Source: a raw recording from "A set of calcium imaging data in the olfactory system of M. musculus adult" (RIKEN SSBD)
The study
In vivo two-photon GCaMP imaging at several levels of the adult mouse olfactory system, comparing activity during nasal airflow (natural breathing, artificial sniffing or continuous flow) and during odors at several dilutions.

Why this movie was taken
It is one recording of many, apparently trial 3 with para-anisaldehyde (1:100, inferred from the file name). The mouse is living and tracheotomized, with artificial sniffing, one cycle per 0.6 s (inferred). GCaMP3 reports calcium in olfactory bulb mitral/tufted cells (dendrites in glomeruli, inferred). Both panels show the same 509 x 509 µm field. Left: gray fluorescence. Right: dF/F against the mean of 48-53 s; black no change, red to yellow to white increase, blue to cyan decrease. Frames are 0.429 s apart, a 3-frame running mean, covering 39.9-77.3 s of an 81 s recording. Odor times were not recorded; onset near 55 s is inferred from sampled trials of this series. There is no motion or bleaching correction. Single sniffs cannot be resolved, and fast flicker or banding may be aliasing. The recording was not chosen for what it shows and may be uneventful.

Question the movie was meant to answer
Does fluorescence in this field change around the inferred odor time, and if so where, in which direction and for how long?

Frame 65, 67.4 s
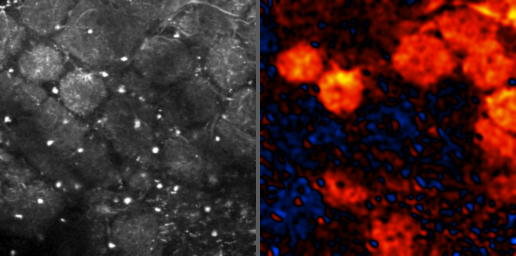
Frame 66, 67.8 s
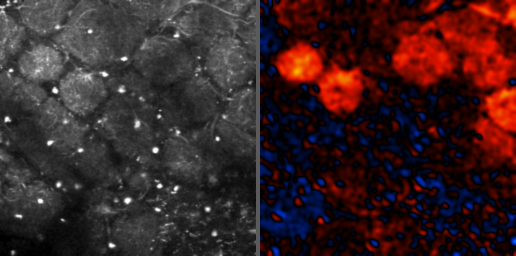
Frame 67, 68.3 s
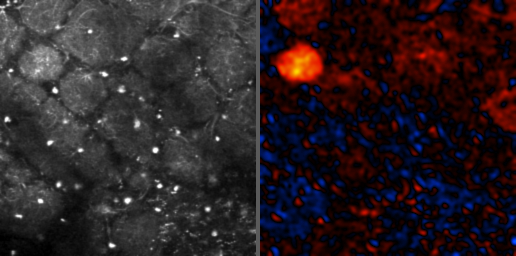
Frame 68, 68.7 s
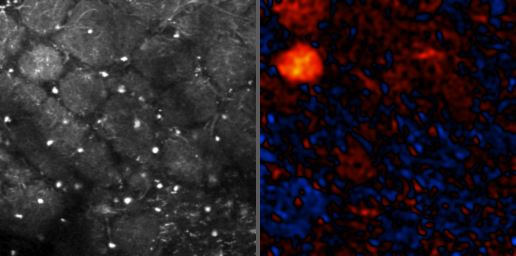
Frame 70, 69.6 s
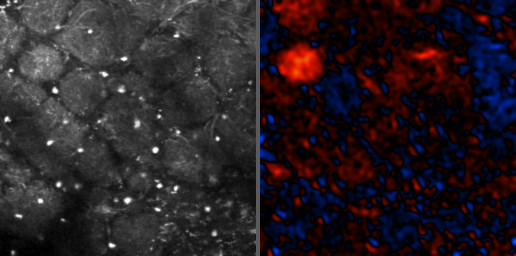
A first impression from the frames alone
A glomerulus that scarcely responds to odor onset becomes active as odor ends. Seen: it creeps up from about 65 s, gains during the collapse, reaches about 18% at 68.7 s and is still 7-8% at 72.6 s (values from notes), while almost all others fall. Its rise begins before the shared collapse, so it is not a pure offset event. It lies next to the late responder, so the two form a local cluster active around odor end. Inference: release from inhibition as neighbours adapt, then offset excitation, or a receptor activated when odor is low. Notes report the rise at collapse in two repeats.

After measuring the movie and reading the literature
Glomerulus silent at odor onset lights at offset
One odor-processing unit in a mouse's olfactory bulb barely responds when an odor arrives, brightens late during the odor, and peaks just as most of its active neighbours switch off, in all three recorded repeats of one odor.

What cannot be tested comes first: there is no trial without odor, at another dilution or with inhibition blocked, and sensory input was not imaged. The cause is therefore unknown.

What is seen is firm. Most responsive glomeruli light up within about a second of the inferred odor onset, adapt, and go dark together near 67.5 s. One glomerulus, cut off by the top edge, behaves otherwise in 3 of 3 trials. In the first six seconds it stays near baseline (-0.6 to +2.0%), although trial 1 shows a small onset rise. From about 62-63 s it climbs, and as the others collapse it jumps to 19.7, 22.9 and 28.5% in trials 3, 2 and 1, then decays over seconds. The first reader was right about the event but placed the rise somewhat late.

It is not an echo of the bright late responder: when that neighbour is at its maximum this glomerulus is flat, and over 90% of the offset signal survives subtraction. Lateral drift predicts under 0.3%. Bright spots dim by 3-5%, mostly from lateral drift; a small focus change remains possible and might contribute to the ramp, but hardly to the peak. The 3-frame averaging blurs timing but cannot make the event. On a whole-field grid of non-ON areas, only boxes on this glomerulus ramp in every trial. The proposed cluster fails, because the late responder is an onset responder that merely outlasts the others.

The reading I prefer, at 45%, is release from suppression with rebound. A second glomerulus is below baseline during odor and above it at offset in 3 of 3 trials, and weak diffuse gain at onset may hide a true dip here. Several measurements oppose a simple version. No dip is visible. Active neighbours lose most drive early, when this glomerulus does not rise; faster fluctuations of the two correlate positively, not negatively; and linear release predicts only about half the peak. A suppressed glomerulus at the left edge never rebounds. Preference for weak odor or an origin in the sensory neurons remains open; published data show that M/T suppression usually accompanies reduced input. A valve event at odor end would not explain the ramp but could add to the peak.

The source paper was not found. The nearest paper opened, PMC13066794, already reports separate onset and offset M/T glomeruli and suggests release of inhibition; suppression that scales with excitation is also known. What is left is a modest detail: a rise during continuing odor before the offset peak, in one truncated glomerulus, with one odor, in one mouse.

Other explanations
1. High-affinity glomerulus preferring weak odor (about 22%). FOR: active while odor washes out, and 39% of categorised M/T glomerulus-odor responses are increase-then-decrease types. AGAINST: no clear transient as odor builds (f37-39: -2.5 to +2.2%), though the 3-frame mean could hide a brief one; it also needs odor or sensory drive to weaken to explain the ramp. Overlaps with the preferred reading.
2. Sensory-neuron origin: receptor inhibition with rebound, or slow arrival/desorption (about 20%). FOR: M/T calcium suppression is nearly always accompanied by suppressed glutamate input, which speaks against purely lateral inhibition. AGAINST: nothing here tests it.
3. Valve, airflow or fixed-clock event at odor end (about 8%). FOR: no blank trial, and all trials share one clock. AGAINST: the earlier ramp, which a valve event would not give.
4. Imaging artefact: spill, drift, focus, hemodynamics (about 5%). Spill and lateral drift are rejected. A small axial component cannot be excluded and could contribute to the ramp, whose time course the drift resembles. It cannot plausibly give a 20-28% peak confined to one glomerulus.

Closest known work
Nearest: PMC13066794 (opened by passages): two-photon M/T dendrite imaging in awake Thy1-GCaMP6f mice, 5 s odors. Distinct glomeruli respond at onset and offset, ON and OFF are anticorrelated, and the authors suggest release of odor-evoked inhibition. Same: offset-active M/T glomeruli. Differs: awake, other odors, shorter odor. Left as new: only the rise during continuing odor before the offset peak, not found in the passages read, in one glomerulus.
- PMC11908152 (preprint, opened): suppressed and non-monotonic M/T glomeruli; suppression scales with population excitation. No offset analysis seen in the passages read.
- PMC8059884 (opened by passages): slow 'facilitating' glutamate rises, and suppression shared by input and M/T calcium. Differs: input imaging, 2-4 s odors.
- PMC8578712 (opened by passages): shaping of glutamate drive; no offset response found in passages read.
- PMC3610170 (opened by passages): apparent offset responses in awake mice when sniff bursts occur. Differs: sniffing here is artificial (inferred).
- PMC3578271 (not opened; abstract): juxtaglomerular neurons code odor offset.

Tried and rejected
Rejected: spill from the late responder; lateral drift as the cause; duplicate files (single-frame residual correlations -0.11 and 0.06); chance fluctuation (pre-odor maximum and whole-field grid); an 'offset cluster' with the late responder.
Narrowed: focus change, small but not zero; ROI as a proportional readout of waning drive, not supported.
Unresolvable: order of rise and collapse.
Processing: the 3-frame mean blurs timing, can hide a short onset transient and can pull the collapse jump forward by about one frame (0.4 s), but cannot create a ramp of several seconds or the peak. There is no projection; each movie is one trial at one plane. Baseline choice sets the zero but not the rise. The excerpt omits times before 39.9 s and after 77.3 s. The field edge truncates the glomerulus, so the ROI may not represent all of it.

